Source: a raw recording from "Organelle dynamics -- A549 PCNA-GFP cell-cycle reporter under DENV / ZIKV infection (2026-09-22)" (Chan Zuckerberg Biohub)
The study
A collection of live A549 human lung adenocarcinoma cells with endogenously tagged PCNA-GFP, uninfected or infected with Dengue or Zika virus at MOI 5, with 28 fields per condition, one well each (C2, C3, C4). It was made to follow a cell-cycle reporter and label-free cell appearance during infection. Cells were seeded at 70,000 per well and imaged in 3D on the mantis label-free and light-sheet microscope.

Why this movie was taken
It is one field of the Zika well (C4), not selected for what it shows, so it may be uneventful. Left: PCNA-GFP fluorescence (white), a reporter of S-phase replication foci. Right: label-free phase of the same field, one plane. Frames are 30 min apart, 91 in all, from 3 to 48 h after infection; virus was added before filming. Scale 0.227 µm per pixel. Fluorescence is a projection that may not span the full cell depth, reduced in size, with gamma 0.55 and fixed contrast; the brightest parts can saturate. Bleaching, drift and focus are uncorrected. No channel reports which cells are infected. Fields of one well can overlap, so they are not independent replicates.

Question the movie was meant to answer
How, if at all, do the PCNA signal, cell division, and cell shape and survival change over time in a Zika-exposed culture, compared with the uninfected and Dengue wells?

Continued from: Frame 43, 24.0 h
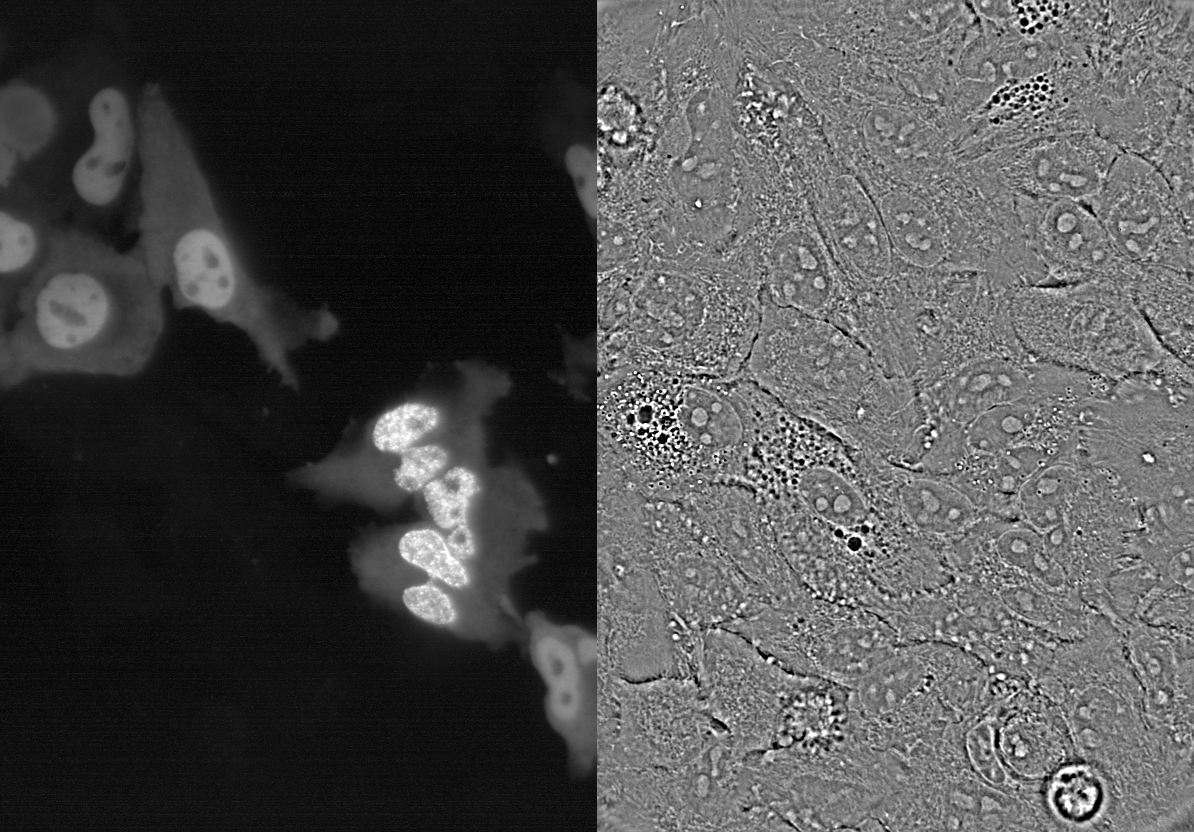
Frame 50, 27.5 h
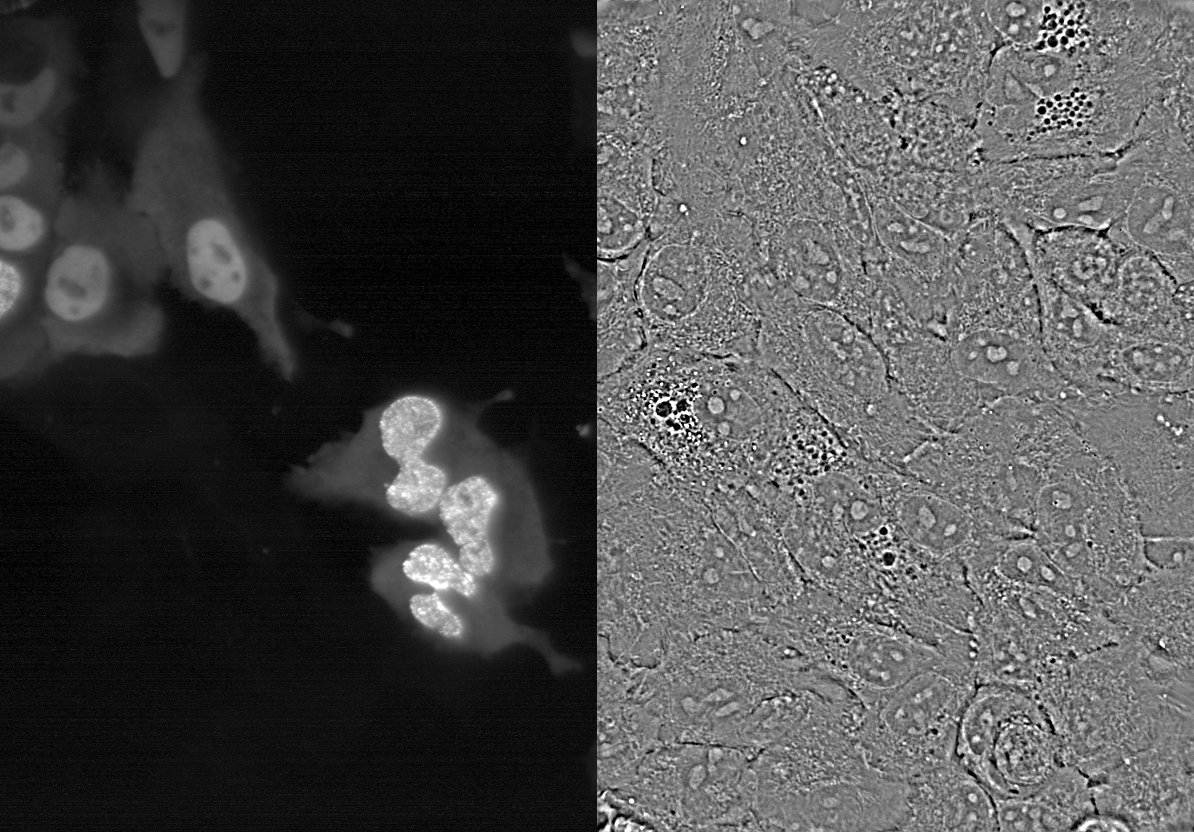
The three binucleate cells move deeper into S phase at different stages. Foci in the lowest nuclear pair coarsen and collect along the nuclear rim, consistent with clamps shifting to late-replicating heterochromatin about 10 h after replication began. The uppermost nuclei swell and round but keep finer foci, so their replication is less advanced. No pair completes S phase. The known daughters still lack foci, the older pair now about 22 h after division, but another labelled nucleus already full of foci moves in at the left edge from 27.0 h, so replication is not confined to the binucleate group.

Their neighbours keep dividing. Near the right edge, one cell rounds and blebs before respreading; another aligns a metaphase plate at 26.5 h and splits by 27.0 h, so its spindle checkpoint is satisfied promptly. The blebbing left-edge cell flattens, and two dim nuclei later lie there, favouring mitosis over death. Near the lower edge, a rounded granular body nests against a crescent-shaped nucleus, possibly a cell-in-cell structure or a large vacuole. There is still no general mitotic block or wave of death.

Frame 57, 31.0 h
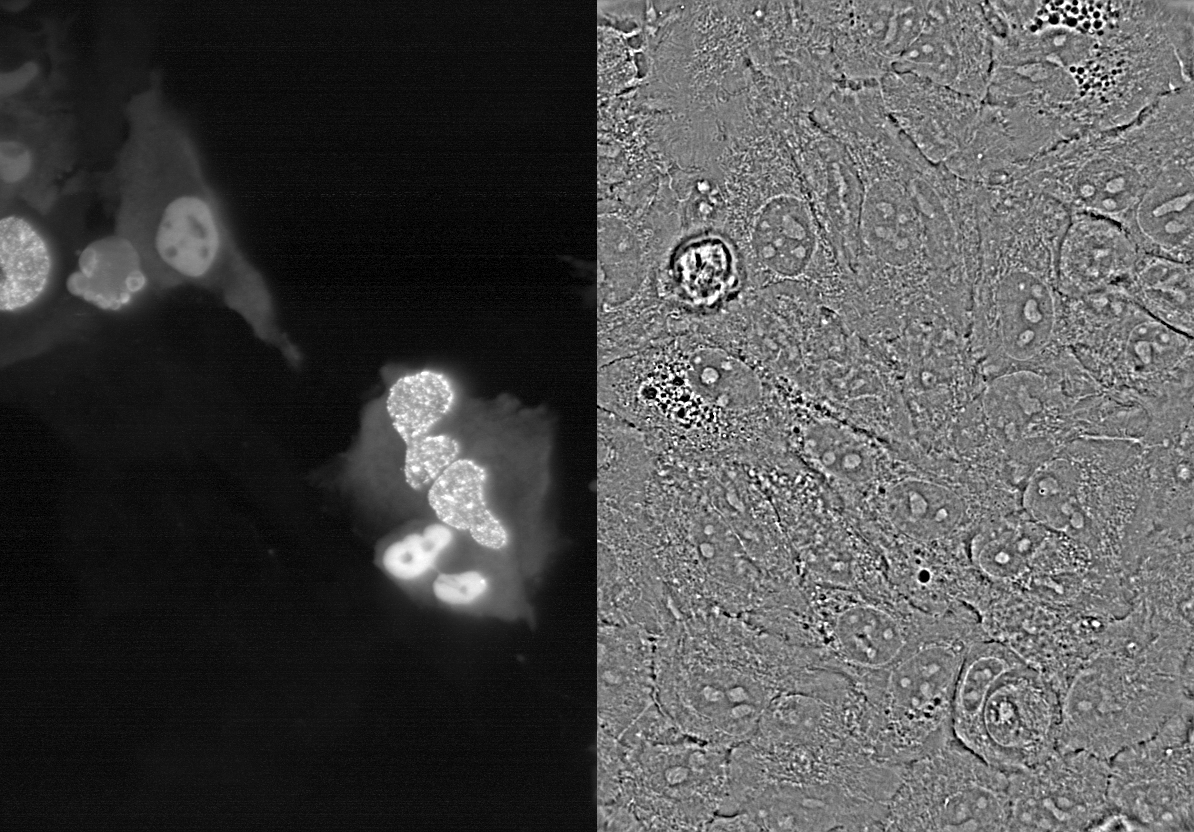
The lowest binucleate cell finishes S phase, one nucleus slightly ahead of the other. Its upper nucleus reduces its PCNA to a few large clusters over a diffuse background by 30.0 h and is even by 30.5 h; its partner still has coarse clusters at 30.5 h and evens out by 31.0 h. Replication therefore took about 13 to 14 h. In uninfected fields of this collection, S phases seen in full last roughly 12.5 to 19 h, so this pace is not evidence of a viral slowdown. The half-hour lag suggests that a shared cytoplasm starts the nuclei together, while each completes its own genome at its own pace. The other two pairs keep dense foci about 10 to 11 h into S, and so does the large nucleus at the left edge.

A focus-free labelled cell, one of the first known daughters, is still spread at 29.5 h but by 30.0 h blebs heavily, then compacts into a granular sphere. Earlier blebbing cells here recovered, but with no S phase in the 24 h since its birth, apoptosis is likelier than mitosis. The timing fits Zika-induced death, but infection is unknown and its labelled neighbour stays spread. Just beside it an unlabelled cell contracts at 29.0 h, splits by 29.5 h and respreads, so local conditions still permit division. The possible cell-in-cell structure persists.

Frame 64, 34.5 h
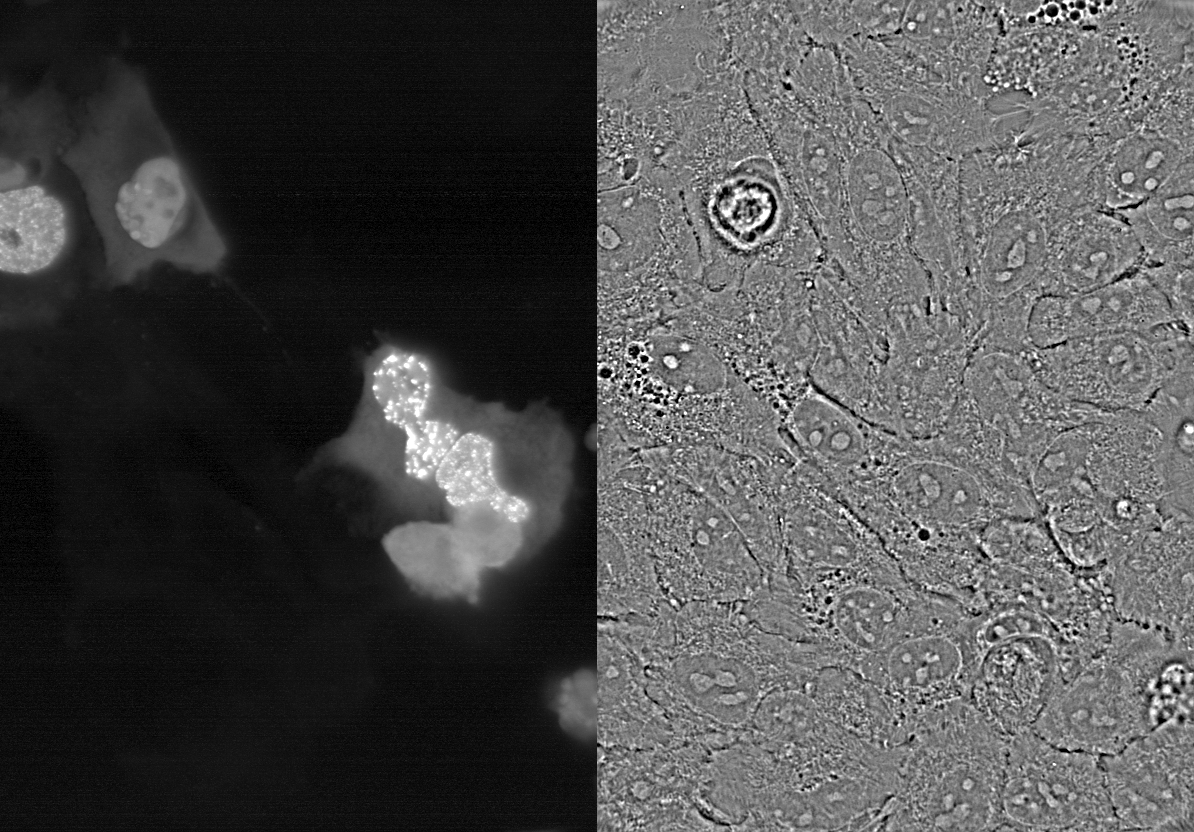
The lowest binucleate cell enters mitosis and divides, showing that its two nuclei shared one cell. Both are intact at 32.0 h; by 32.5 h PCNA fills a single sphere crossed by one dark bar, and by 33.5 h two daughters have separated. A single PCNA-excluding bar suggests that both chromosome sets met on one metaphase plate. G2 lasted about 1 to 2 h. How the chromosomes were shared between daughters is not visible. PCNA still fills the daughters without distinct nuclei at 34.5 h, unlike the faster recovery of the first labelled division. Either this lineage rebuilds PCNA-rich nuclei slowly, as suspected for the granular cells at 3 h, or these daughters are failing.

The uppermost pair now carries fewer, larger foci, many at the nuclear rim, consistent with late S; the middle pair and the large nucleus at the left edge keep denser foci.

The blebbed, probably apoptotic cell moves onto its labelled neighbour's nucleus by 32.0 h and stays there, so it may be engulfed or simply overlying. Its bright beads should not be read as the neighbour's replication foci. A granular, labelled body at the right edge may also be dying, but division continues and infection remains unknown.

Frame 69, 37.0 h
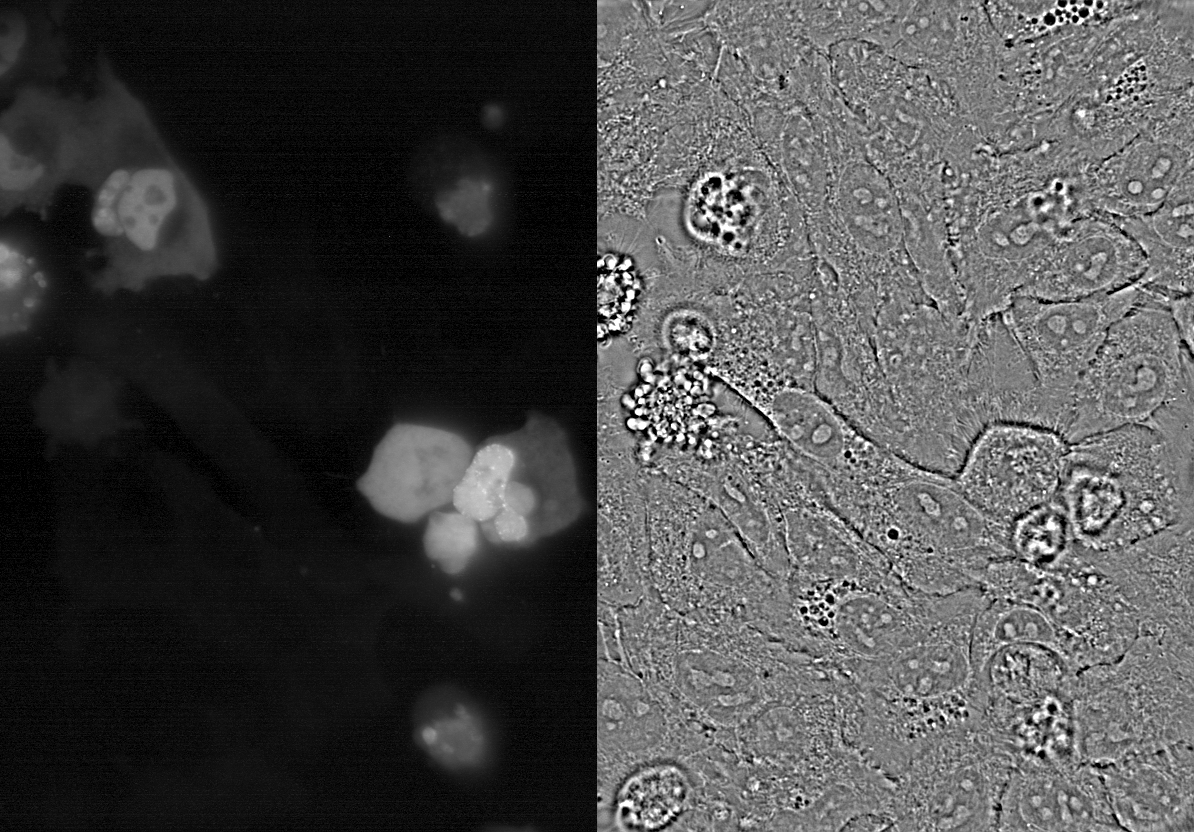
Cell death now accelerates while replication continues. At the left edge, a labelled nucleus full of PCNA foci is intact at 36.0 h, but by 36.5 h its cell is a blebbed, granular body, probably apoptosis after at least 9 h in S phase. The neighbouring droplet-rich cell collapses into a mass of blebs by 37.0 h, opening a cell-free gap, and another blebbing sphere appears near the lower edge at 35.5 h. The daughters of the lowest binucleate cell bleb at 35.0 h and stay compact and granular, favouring death soon after mitosis, although this lineage has respread before.

The uppermost pair sheds its foci together at 35.0 to 35.5 h, after roughly 15 h of S phase. By 37.0 h PCNA fills the contracted cell, ringed by retraction fibres, as expected on mitotic entry. The middle pair keeps sharp foci through 36.5 h; their softness at 37.0 h, when the fluorescence is less sharp, is too brief to read as the end of S phase.

This clustering fits Zika-induced death better than earlier isolated losses, but crowding, phototoxicity or mitotic errors could contribute; the control wells are needed.

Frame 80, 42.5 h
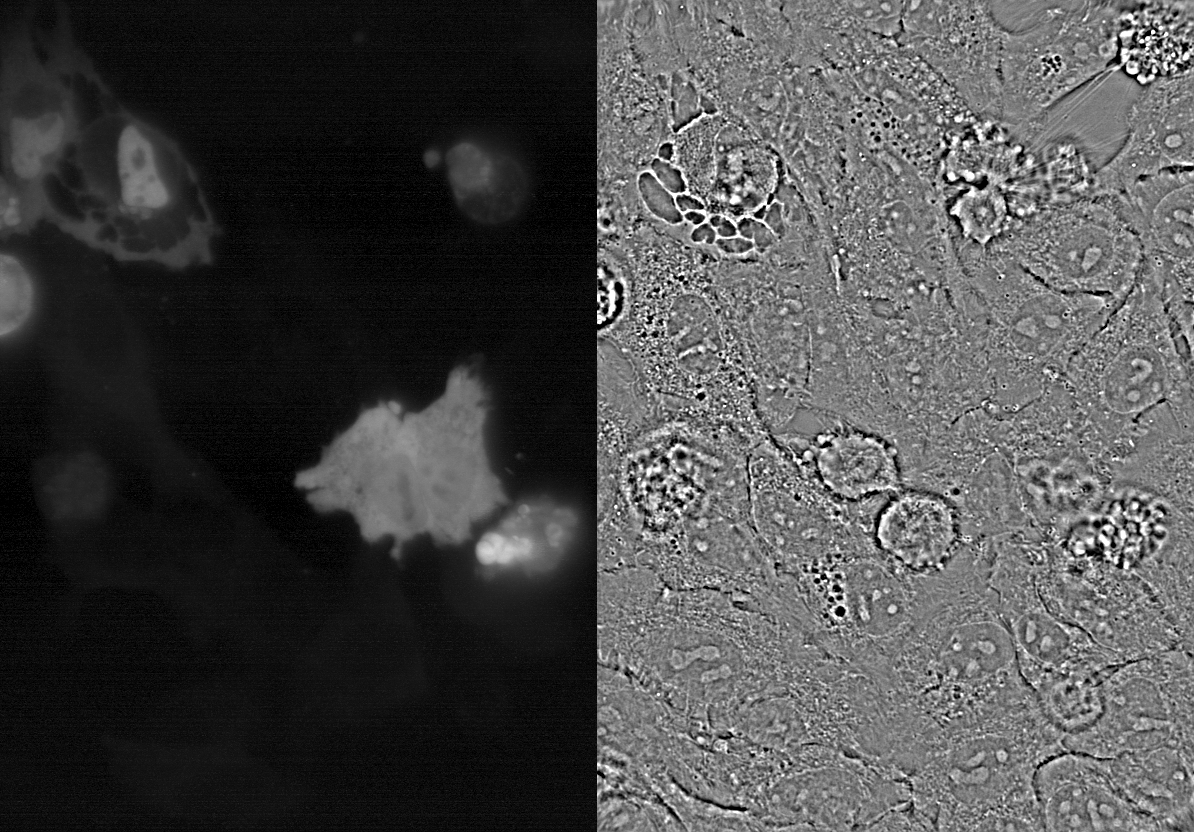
Nuclear PCNA recovery and survival diverge within the binucleate lineage. The uppermost cell has divided by 37.5 h, and its adjoining daughters ruffle, spread and survive. At 42.5 h PCNA still fills them without clear nuclei, again supporting slow post-mitotic import or failed nuclear reassembly. In the middle cell, sharp foci fill narrowed, lobed nuclei from 37.5 to 41.5 h, about 20 h after replication began and well beyond the 13 to 15 h of its siblings, so replication may have slowed or stalled. By 42.0 h the cell blebs and its nuclei condense, and by 42.5 h it is a granular body with bright remnants, probably dying in S phase.

The upper labelled cell carrying the apoptotic body develops large, PCNA-excluding vacuoles from about 39.0 h, while its nucleus narrows. Zika causes ER-derived vacuolation in other work [PMC6971992], but swollen endolysosomes after engulfment could look similar.

An unlabelled neighbour rounds onto retraction fibres at 40.5 h and is replaced by flattening cells by 41.5 h. A central, apparently unlabelled cell is a sphere at 42.0 h and a pair by 42.5 h. At upper right, another sphere becomes a blebbing pair in the same half hour, probably daughters, while a separate cell in the corner pulls back into a dense granular mass, probably dying. Neighbours close the earlier gap, so division and repair continue alongside death.

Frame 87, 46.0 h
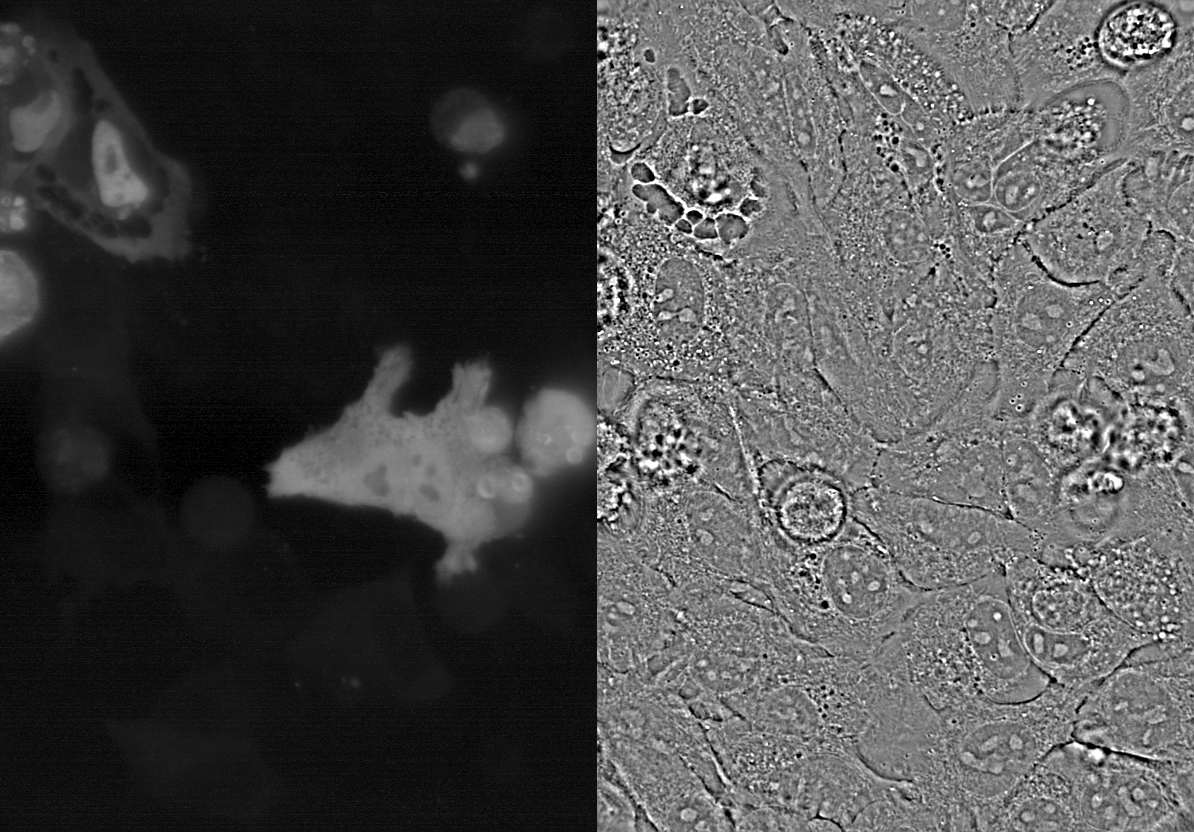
Nuclei have re-formed in the surviving binucleate-lineage daughters, so reassembly has not failed outright. From 43.5 h PCNA-free nucleoli sharpen in two territories, yet the clamp stays as abundant in the cytoplasm as around them, more than 8 h after division; slow import or altered reporter retention remains possible. The daughters extend ruffling arms, and the seam between them is no longer visible. They may have merged back into one binucleate cell, though a projection could hide a boundary.

Their dying sister breaks up. Its PCNA-bright remnants round into a compact body by 43.0 h, which dims abruptly by 44.0 h. The blebs then become smooth spheres, consistent with late apoptosis and swelling.

Neighbours still divide: the central pair flattens by 43.0 h and the upper-right blebbing pair respreads, so those were exiting mitosis. The dense cell in the upper right corner does not recover; it stays compact and is a rounded granular body by 46.0 h, probably dead. At 44.5 h a large, still-flat cell near the lower left shows two separated chromosome bars, a clear anaphase, and a sphere near the right edge becomes a pair by 45.0 h that then flattens. A weakly labelled central cell rounds by 45.5 h, probably entering mitosis. The vacuolated cell stays attached with its large vacuoles still present, about 7 h after they appeared, so its fate is open.

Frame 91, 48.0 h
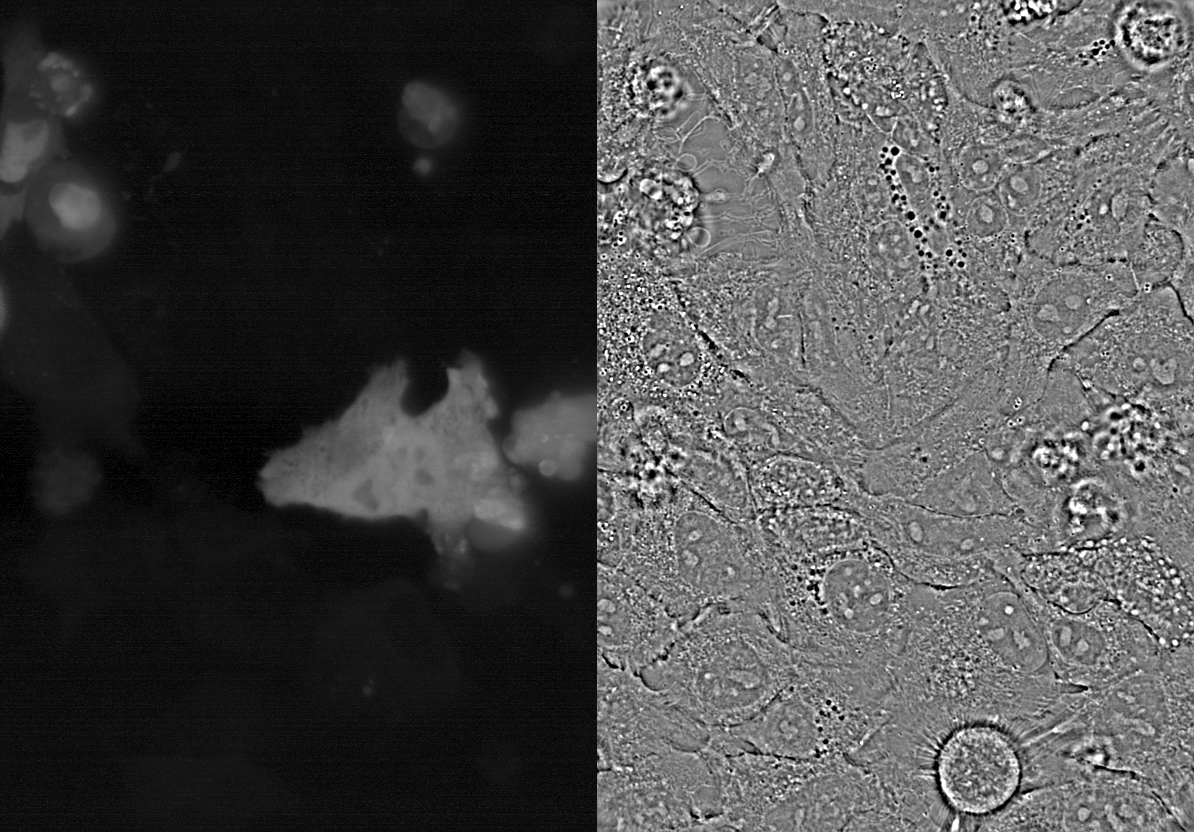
The vacuolated PCNA-positive cell now collapses, about 7 h after its vacuoles appeared. At 46.5 h it is pulling off its substrate, leaving membrane fragments and long retraction fibres. Its nucleus crumples and compacts by 47.0 h, and by 48.0 h a granular sphere surrounds it beside a gap still open. PCNA stays concentrated in the shrunken nucleus rather than dispersing, which favours death over mitosis. This cell, one of the first known daughters, showed no replication foci in the roughly 41 h between its birth and collapse. Zika causes vacuolation followed by paraptosis-like death in other work [PMC6971992], but this cell's infection is unknown and it may have engulfed a dying neighbour.

The central rounded cell divides by 46.5 h and its daughters flatten over the next hour or so, confirming mitosis. Near the lower edge a large smooth cell rounds onto radiating retraction fibres by 48.0 h, probably entering mitosis.

The binucleate-lineage survivors stay spread, their PCNA still abundant in the cytoplasm about 10 h after division. Division thus persists to 48 h while late deaths accumulate; only the control wells can show whether Zika causes them.

